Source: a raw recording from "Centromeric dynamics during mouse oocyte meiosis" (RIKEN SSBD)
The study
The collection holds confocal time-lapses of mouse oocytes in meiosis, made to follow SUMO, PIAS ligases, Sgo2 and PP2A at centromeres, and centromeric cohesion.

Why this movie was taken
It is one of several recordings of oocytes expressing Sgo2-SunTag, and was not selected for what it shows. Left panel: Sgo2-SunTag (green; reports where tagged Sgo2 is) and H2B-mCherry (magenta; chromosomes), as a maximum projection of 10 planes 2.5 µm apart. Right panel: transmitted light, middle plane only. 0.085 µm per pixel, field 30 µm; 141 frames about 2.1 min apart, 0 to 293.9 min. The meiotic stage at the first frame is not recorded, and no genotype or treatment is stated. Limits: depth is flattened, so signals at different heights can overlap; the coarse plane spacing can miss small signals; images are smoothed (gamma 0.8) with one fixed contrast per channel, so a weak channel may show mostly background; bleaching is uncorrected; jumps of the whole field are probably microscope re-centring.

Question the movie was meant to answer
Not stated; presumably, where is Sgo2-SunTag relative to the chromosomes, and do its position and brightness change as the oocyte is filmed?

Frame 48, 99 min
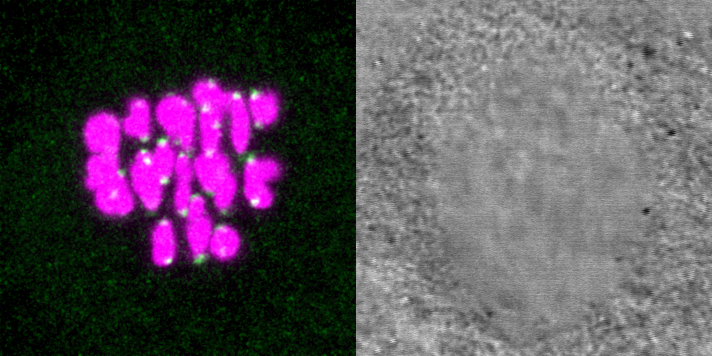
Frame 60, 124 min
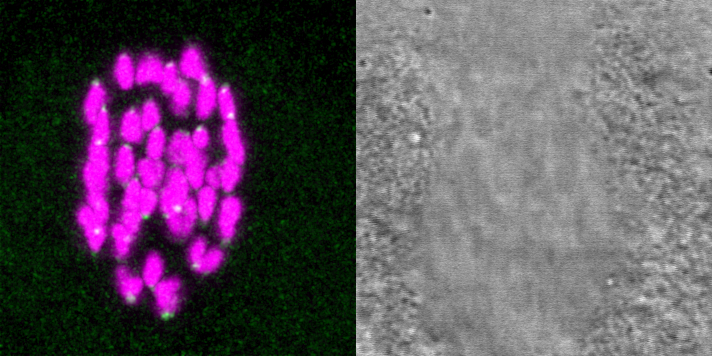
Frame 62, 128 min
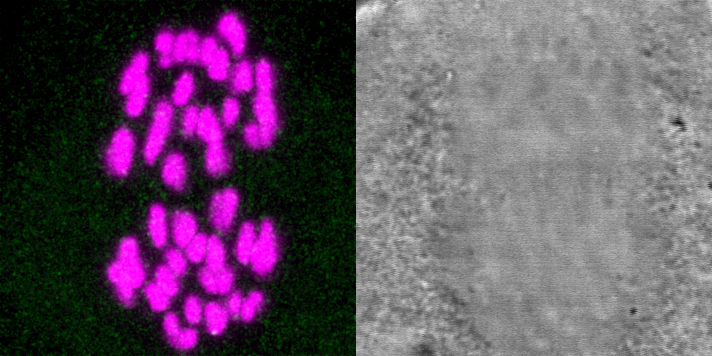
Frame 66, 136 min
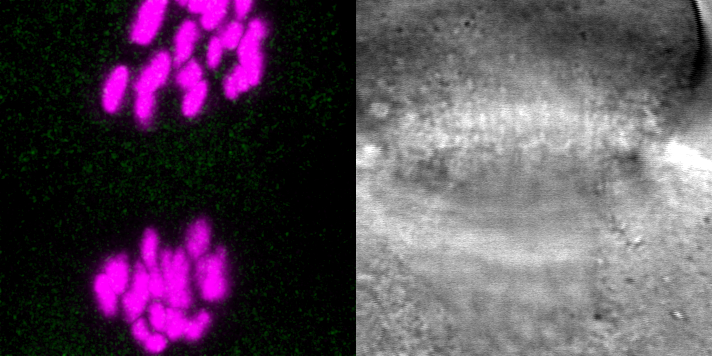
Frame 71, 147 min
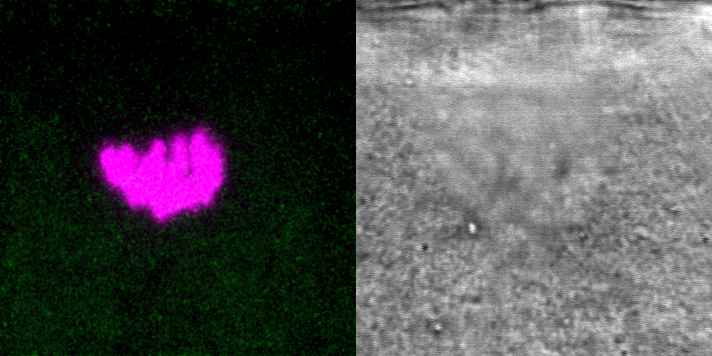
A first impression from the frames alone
Geometry hints that bivalents really were scattered along the spindle when anaphase I began. The notes leave open whether the wide axial spread is poor congression or an oblique plate. The transmitted-light zone offers an extra test. By 124-128 min it is a column roughly 14-16 µm wide that runs nearly across the 30 µm field, so the spindle probably lies fairly close to the image plane. A flat plate on such a spindle should project as a narrow band. Instead the bivalents stack in about three tiers over some 16 µm at 109-118 min, and each daughter set still spans about 14 µm along the axis at 128 min. If the scatter is real, cohesin cleavage started synchronously with many bivalents off the equator. It is known that the mouse oocyte checkpoint tolerates a few misaligned bivalents, but this would be an extreme case. The weak point is that transmitted light has no true optical sectioning, and the oocyte may have been rolling.

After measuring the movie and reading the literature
Scattered-looking chromosomes are probably a tilted plate
In one mouse egg the chromosomes look scattered along the spindle just before they separate, but the flattened images are more simply explained by an ordinary plate of chromosomes seen at a slant, although some real scatter cannot be ruled out.

The test that would settle this, each bivalent's height in the original z planes, cannot be run. A repeat model fit also came out partly against my reading. The claim is therefore narrow: in 1 oocyte, the scattered appearance is more simply explained by a slanted plate than by real scatter, and some real scatter remains possible.

At metaphase I, bivalents normally lie in a flat plate across the spindle. Here they fill 15.6 by 14.7 µm in projection just before anaphase, and the daughter sets are about 11-13 µm deep, not 14. Maximum projection discards height, so a slanted plate alone could produce this spread.

Overlap is the main clue. Bivalents scattered through a thick side-on spindle should hide one another; simulations give about six separable objects, against 10-15 for a plate tilted 50-60 degrees. The movie gives medians of 18, 15 and 14 objects in frames 1-20, 21-44 and 45-57, all 57 frames counted. Near face-on sibling L16 gives 17 and side-on L5 gives 4; the fit identifies a thin side-on plate in 4 of 4 side-on sibling frames. The width of the set falls gradually over the same windows, and the transmitted-light zone is nearly round in sampled frames to 40, as for a spindle first seen nearly end-on. Early frames are incompatible with an in-plane spindle.

Anaphase agrees but is weaker. Set separation is 14.2 µm at frames 62-63, against at least 19.2 µm in L5 at a comparable time, and later rises to 23.1 µm as the lower set thins. Yet L5's own sets are 7-10 µm deep, so set depth tells little.

Against: the two fits disagree near anaphase. The first puts frame 57 at 50-60 degrees and disfavours tilt 0. The second still favours 60 degrees at frames 48 and 52, but at frames 55 and 57 its best case is 30 degrees with 6 µm of half-scatter, and tilt 0 is only slightly worse than 60. It also prefers large scatter in slanted sibling frames, so it may over-call, but it cannot be dismissed. Homolog tracking does not decide.

Seen: spread, little overlap, gradual narrowing, delayed separation. Inferred: tilt and turning. Untested: axial position and checkpoint state. Tolerance of a few misaligned bivalents is known (PMC3898714); alignment is measured in 3D elsewhere (PMC12457643). The source paper was not found. I give the slanted plate 78%.

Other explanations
(a) Moderate tilt plus substantial real scatter (several bivalents off the equator): the first fit gave frame 57 tilt 50-60 degrees, with half-scatter up to 4.5 µm acceptable (chi2 1.8); the second fit prefers tilt 30 with 6 µm at frames 55 and 57. But the second fit also picks 6 µm for L16 frames 10 and 14 and L8 frame 10, at tilts of 60-75 degrees, where L8 is later a thin plate, so it may over-call scatter in slanted views, unless scatter was real there too. About 16%.
(b) First reader's case, spindle near the image plane with true scatter: at frame 57 chi2 10.6 in a check but only 4.4 in a check, so not excluded at that frame by the second fit; poor at frames 1, 30 and 50 (60.6, 24.8, 20.0). About 5%.
(c) Pole-stalling test, predicted by (b): 10 regressions; none significantly negative except lower set frames 63-64 (-0.047, p = 0.05); 4 of 4 slopes for frames 61-63 are positive, up to 0.091. Noisy, does not decide.
(d) Re-centring moves both sets together (2.5-2.9 µm in x, frame 61 to 62) and cannot create spread. About 1% for other causes.

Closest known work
PMC3898714 (passages opened), nearest: states that meiosis I is unaffected by rare misaligned bivalents, citing earlier work. Same: anaphase despite unaligned bivalents. Differs: few bivalents or engineered univalents, not a whole scattered set. PMC12457643 (passages opened): measures chromosome alignment in mouse oocytes in 3D, with control chromosomes aligned on a plate; this movie lacks that measurement. PMC3220673 (listing only, not opened): SAC robustness in mouse oocytes. Left as new: nothing shown; only whether many bivalents can be off-equator at anaphase onset, which is untested here.

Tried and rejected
Depth from brightness: saturated. Homolog stall test: noisy. Transmitted-light width: not trusted from frame 55. L8 and L16 set separations (7-10 µm, overlapping sets) not used as true distances. Frame 1 fits poorly at every tilt (chi2 at least 11.4). My first submission gave 90% and said side-on scatter was rejected; the recheck does not support that for frames 55-57, so it is withdrawn. It also called L5 narrow at anaphase without reporting that its daughter sets are 7-10 µm deep. L5 separations after frame 39 are clipped and are lower bounds.

